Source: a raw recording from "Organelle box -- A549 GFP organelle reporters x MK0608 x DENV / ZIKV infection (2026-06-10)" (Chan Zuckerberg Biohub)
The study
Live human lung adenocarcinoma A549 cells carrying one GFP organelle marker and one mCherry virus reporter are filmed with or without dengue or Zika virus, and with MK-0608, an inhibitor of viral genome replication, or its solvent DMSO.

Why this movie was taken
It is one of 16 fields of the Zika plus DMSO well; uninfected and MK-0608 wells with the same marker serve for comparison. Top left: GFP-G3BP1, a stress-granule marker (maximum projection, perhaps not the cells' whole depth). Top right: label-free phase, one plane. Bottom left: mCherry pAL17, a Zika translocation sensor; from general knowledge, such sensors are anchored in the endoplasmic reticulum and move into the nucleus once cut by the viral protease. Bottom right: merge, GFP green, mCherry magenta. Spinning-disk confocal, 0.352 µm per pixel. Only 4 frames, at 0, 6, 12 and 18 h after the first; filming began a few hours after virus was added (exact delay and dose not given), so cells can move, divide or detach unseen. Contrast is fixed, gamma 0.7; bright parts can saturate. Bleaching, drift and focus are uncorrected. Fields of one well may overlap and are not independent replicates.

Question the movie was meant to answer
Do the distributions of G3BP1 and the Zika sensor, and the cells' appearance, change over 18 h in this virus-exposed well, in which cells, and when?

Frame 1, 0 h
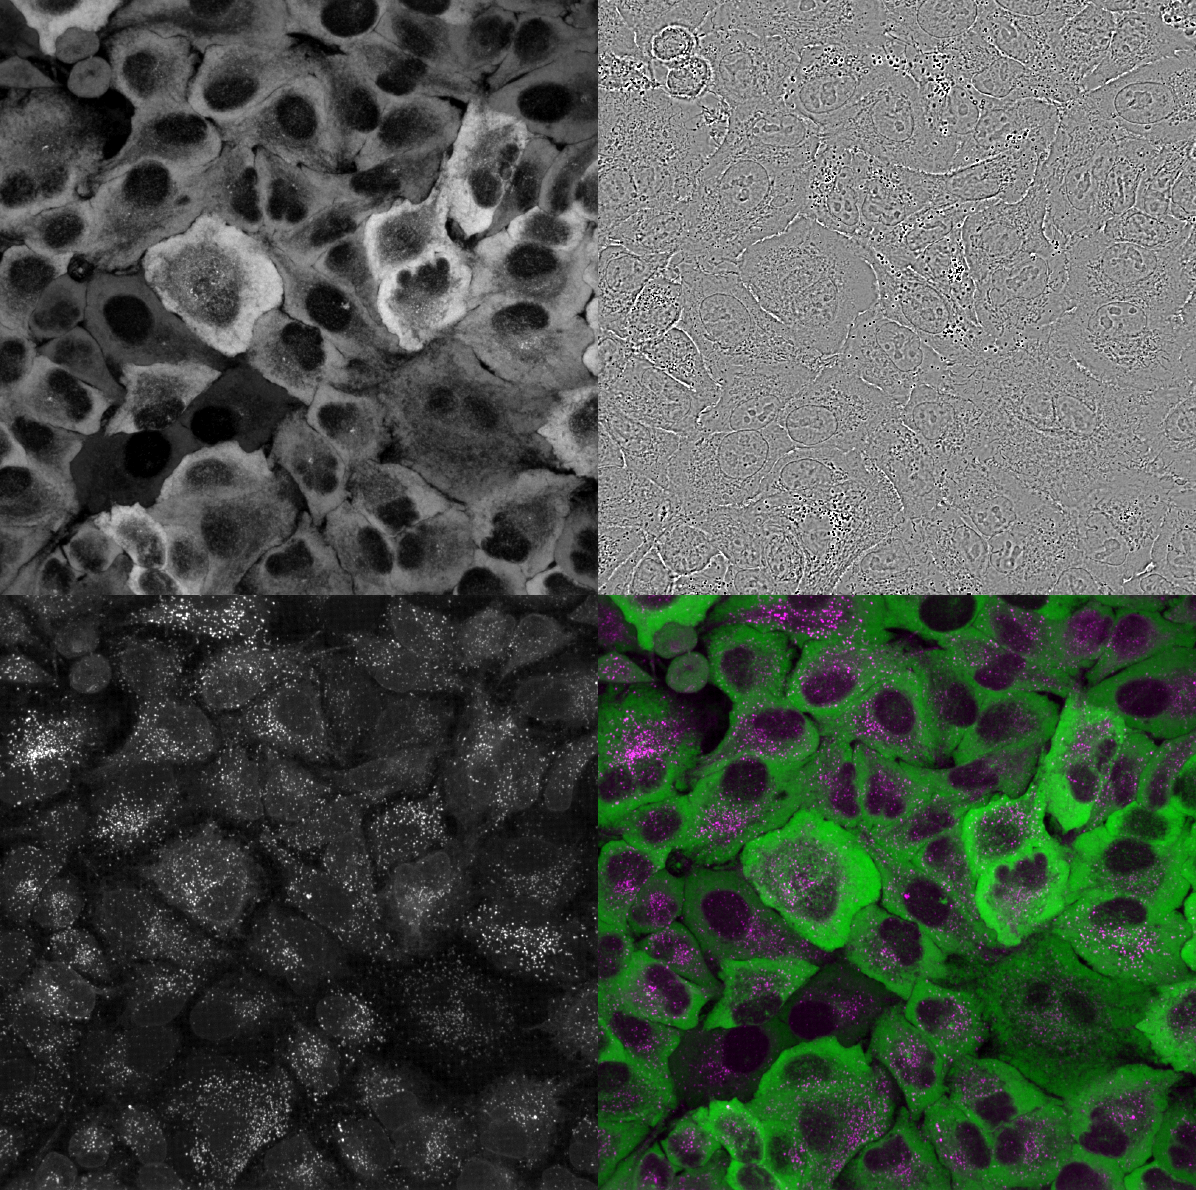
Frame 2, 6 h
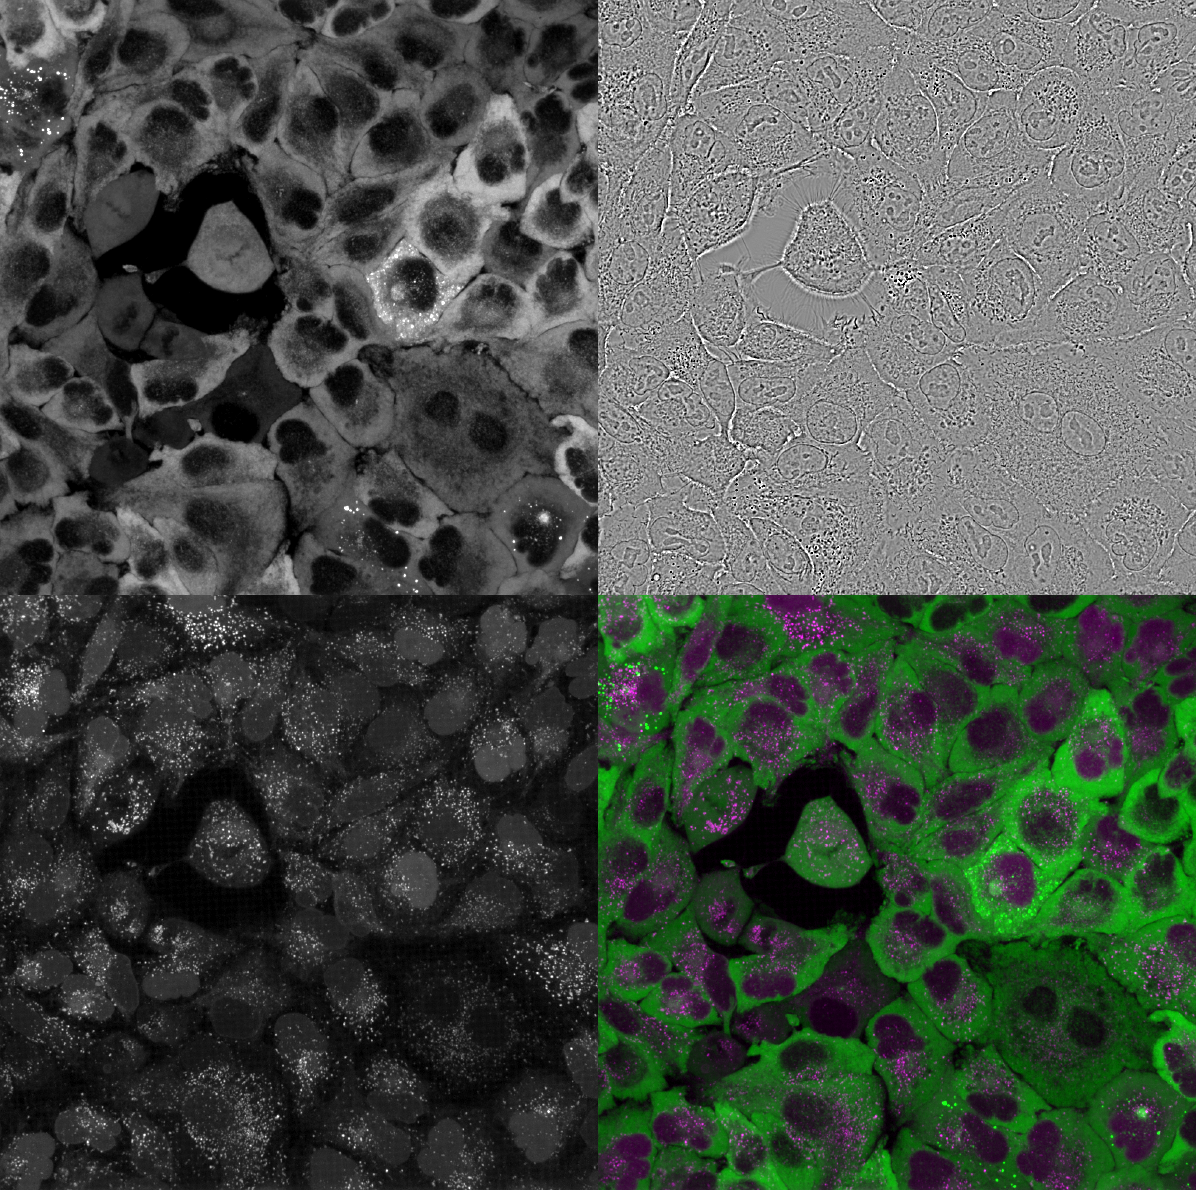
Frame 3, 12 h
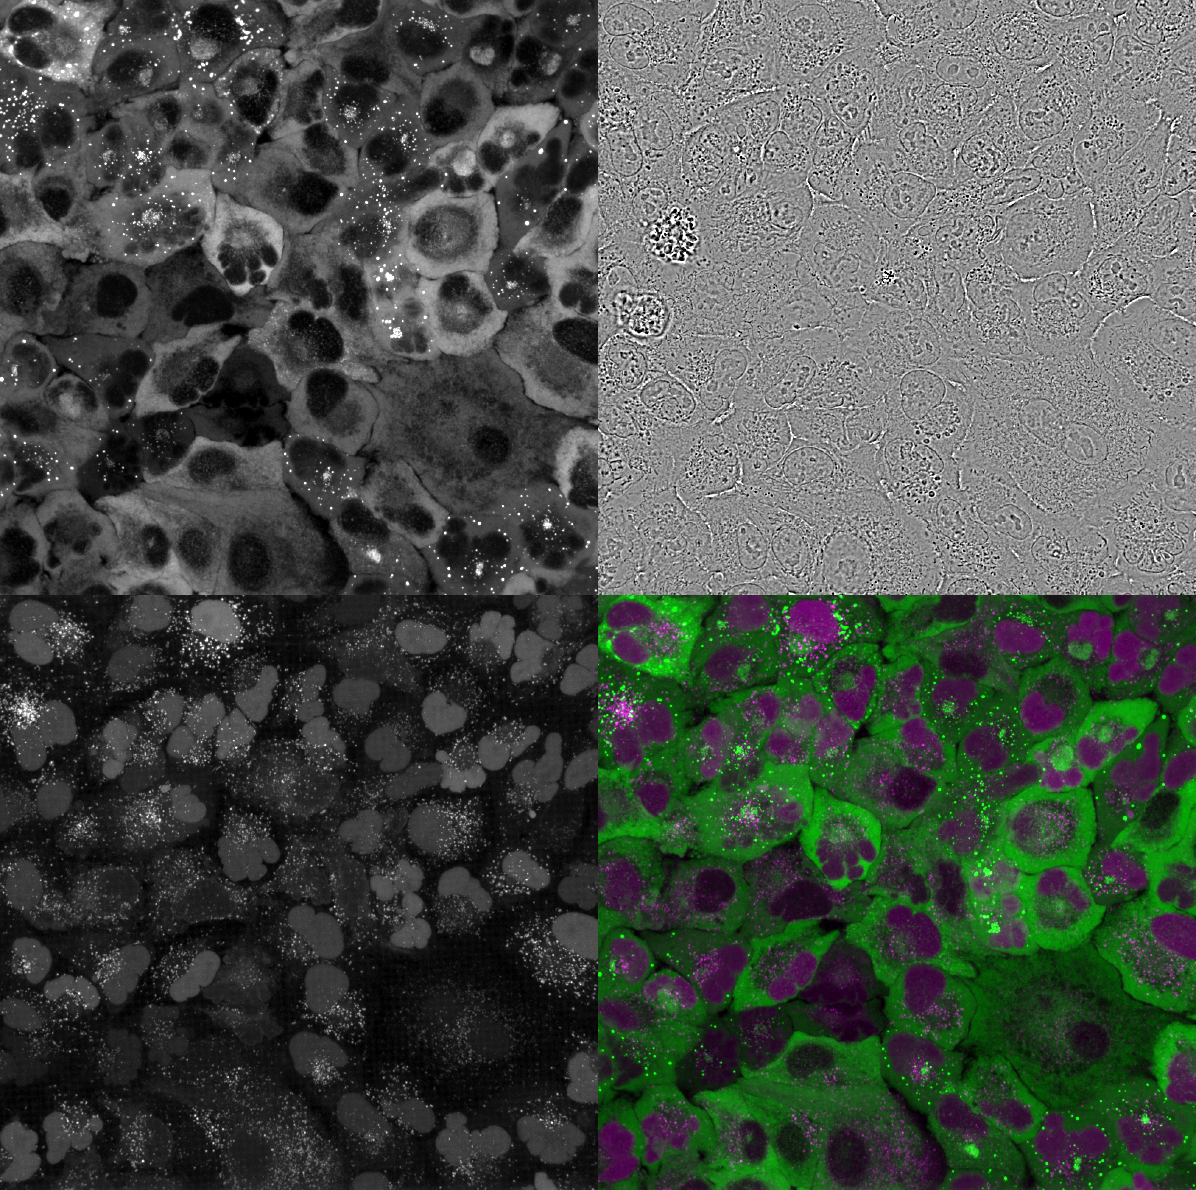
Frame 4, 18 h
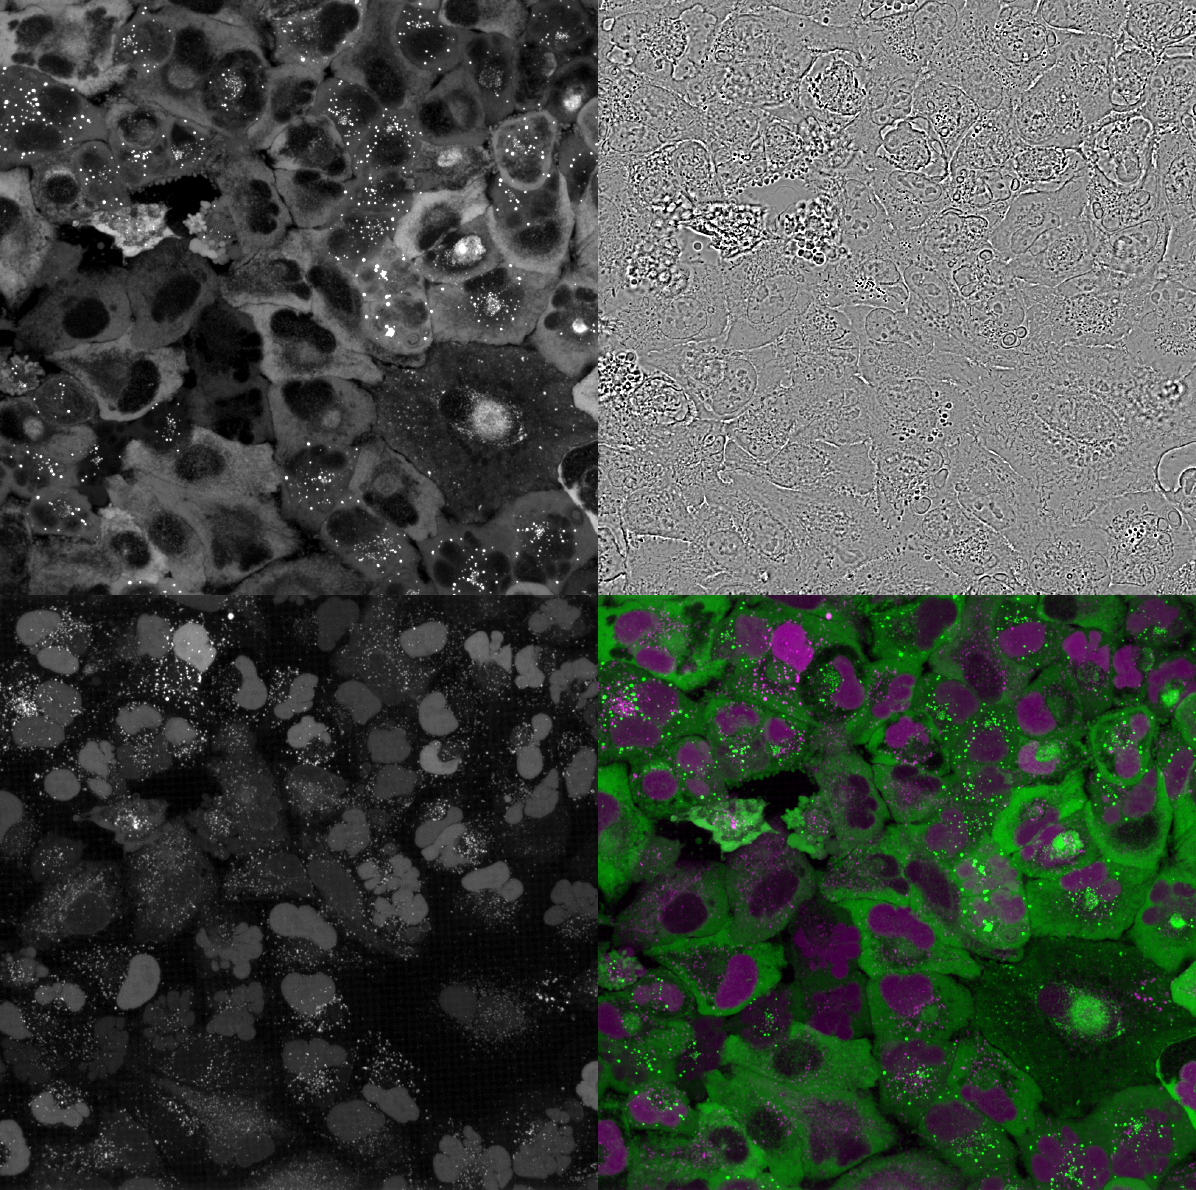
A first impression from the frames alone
The giant cell forms one outsized G3BP1 patch with very fine puncta, unlike the coarse granules of its neighbours. Between 12 and 18 h this cell gains a G3BP1 patch about 14 µm across against its nuclei, many fine puncta and dimmer cytoplasm, while smaller neighbours mostly have a few coarse granules. The patch could be a scaled-up replication-site association, a clustered stress-granule mass, or G3BP1 entering or overlying the second nucleus, which a projection cannot separate. Its size suggests that the assembly may scale with cell or nuclear size. It also responds late although its sensor had begun to move by 12 h.

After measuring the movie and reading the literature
Giant Zika-exposed cell builds an unusually wide G3BP1 body
In one giant two-nucleus cell in a Zika-infected well, the stress-granule protein G3BP1 gathered between 12 and 18 h into a body about 12 µm wide over or against one nucleus; 19 smaller patches measured in the same well were 3.5–8 µm wide, and three other very large cells had none or a faint small one, so the idea that it scales with cell size is not supported.

Two tests the claim needs cannot be run: z planes for position, and labels for dsRNA, NS3 or ER for identity. The third, scaling with cell size, came out against the claim.

What is seen is real, in one cell. Through 12 h the giant binucleate cell has no G3BP1 body. At 18 h a patch 12 µm wide, about ten times brighter than its cytoplasm and unsaturated, lies over or against the second nucleus. The cytoplasm dims by 44% from 12 to 18 h, against 18% for the field, and small puncta appear. These are clearly dimmer than those of neighbours (peak 50 against 127), but their smaller width (0.69 against 0.79 µm) is below one pixel. The sensor had already doubled in both nuclei by 12 h.

The patch is an extreme of a recurring kind. Smaller patches, 3.5–8.2 µm, occur in all four Zika + DMSO fields, all of one well. In late frames 0 of 5 detector hits in one MK-0608 field and 0 of 5 in one uninfected field were smooth juxtanuclear bodies, against about 13 in four infected fields; this was judged by eye, and the detector missed several known patches. Within the patch, sensor puncta match the perinuclear cytoplasm rather than the free nucleus, which favours a cytoplasmic body. The maximum projection creates the apparent overlap with the nucleus and could hide an earlier body outside its z range; it is unlikely to create a tenfold local rise.

The likeliest cause, inferred at about 45%, is G3BP1 at the Zika replication compartment, which is compact and indents the nucleus (PMC8699624) and gathers at the organising centre in A549 cells (PMC13288479). G3BP1 has been placed at Zika replication complexes in Huh7 cells (PMC6613768). Against it, an A549 RL-KO study found no such enrichment (PMC10830107). The ring that first suggested a viroplasm is clear in the giant and slight in one of 19 other patches, and the sensor is higher at the centre in only 7 of 20. A cluster of unresolved stress granules remains a strong rival (about 30%).

Scaling fails on counts. The giant (3572 µm2) has the largest patch, but as a share of cell area (3.1%) it is at the low end of six ordinary patch-bearing cells (3.2–8.2%). Of three other large cells (1390–1850 µm2), two had no patch and one a faint 3.7 µm patch. One giant cell cannot establish a size law.

What remains new is small: the live timing and unusual width in one giant cell. The record does not discuss it.

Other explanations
1. Dense cluster of tiny stress granules or RNA granules near the centrosome/Golgi: about 30%. For: puncta surround the patch and many neighbours have granule clusters in the same place, which may form a continuum with the smooth patches. Against: the patch is smooth and unsaturated, though finer texture is unresolved.
2. Late, pre-death collapse of cytoplasm or organelles trapping G3BP1, not specifically viral: about 15%. For: 44% dimming, vacuoles by the nuclei in phase at 18 h; one other patch cell (C6_6 at 82,346) looks shrunken. Against: the giant keeps its outline and sensor-filled nucleus.
3. G3BP1 entering nucleus 2: about 6%. For: overlap in projection. Against: sensor puncta at perinuclear density; nucleus 1 stays dark for GFP. Not excluded without z planes.
4. Overlying debris or cell, focus or z-range change, display: about 4%. Phase does look different at 18 h, so a focal shift is possible. A body outside the z-range before 18 h cannot be ruled out, but puncta appear throughout the cell at the same time and the patch is not saturated.

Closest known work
Nearest: PMC6613768 (opened, passages): G3BP1 localises with dsRNA/NS5 and co-isolates with Zika replication complexes in fixed Huh7 cells. Same: virus-associated redistribution of G3BP1. Differs: no live timing, other cell line, no giant cell. Left as new: only the live 12–18 h appearance and the unusual width in one giant A549 cell.
PMC8699624 (opened, passages): one toroidal or spherical Zika viroplasm beside a bean-shaped nucleus in SNB19 cells. Same: position and nuclear cupping. Differs: ring is seen in few of our patches; no G3BP hit in the passages returned.
PMC13288479 (opened, passages): Zika/West Nile replication vesicles gather as an aggresome in A549; G3BP1 shown only for West Nile, as a stress-granule marker (Fig 2J caption).
PMC10754076 (opened, passages): live Zika replication compartments merging from ER clusters; no G3BP hit in the passages returned.
PMC10830107 (opened, passages): stress granules in about 10% of Zika-infected A549 RL-KO cells and G3BP1 NOT enriched in replication organelles; contradicts the replication-site reading.
No paper on G3BP1 patch size against cell size found (one search).

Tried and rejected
First automatic patch detection was rejected: about 30 hits per frame in uninfected and 0 h fields too. A stricter version (2.2x above its surroundings) recovered 5 of 5 main 18 h picks but only 1 of 4 at 12 h, 0 of 2 and 1 of 3 in C6_14; at 18 h it gave 11, 6, 7, 8 hits in infected fields and 4 and 4 in the controls, so raw counts do not discriminate well and only the eye-classified images do (not blinded). Its zero in controls is therefore weak evidence.
Patch widths are from hand-picked examples; one pick (main frame 2, 504,108) was bright cytoplasm and is excluded, and some small patches have up to half their pixels saturated. Whole-field puncta counts include noise. Outlines are by eye; the six small cells were chosen because they have patches, so no prevalence or size regression. The ring and central sensor, first read as viroplasm-like, did not generalise.

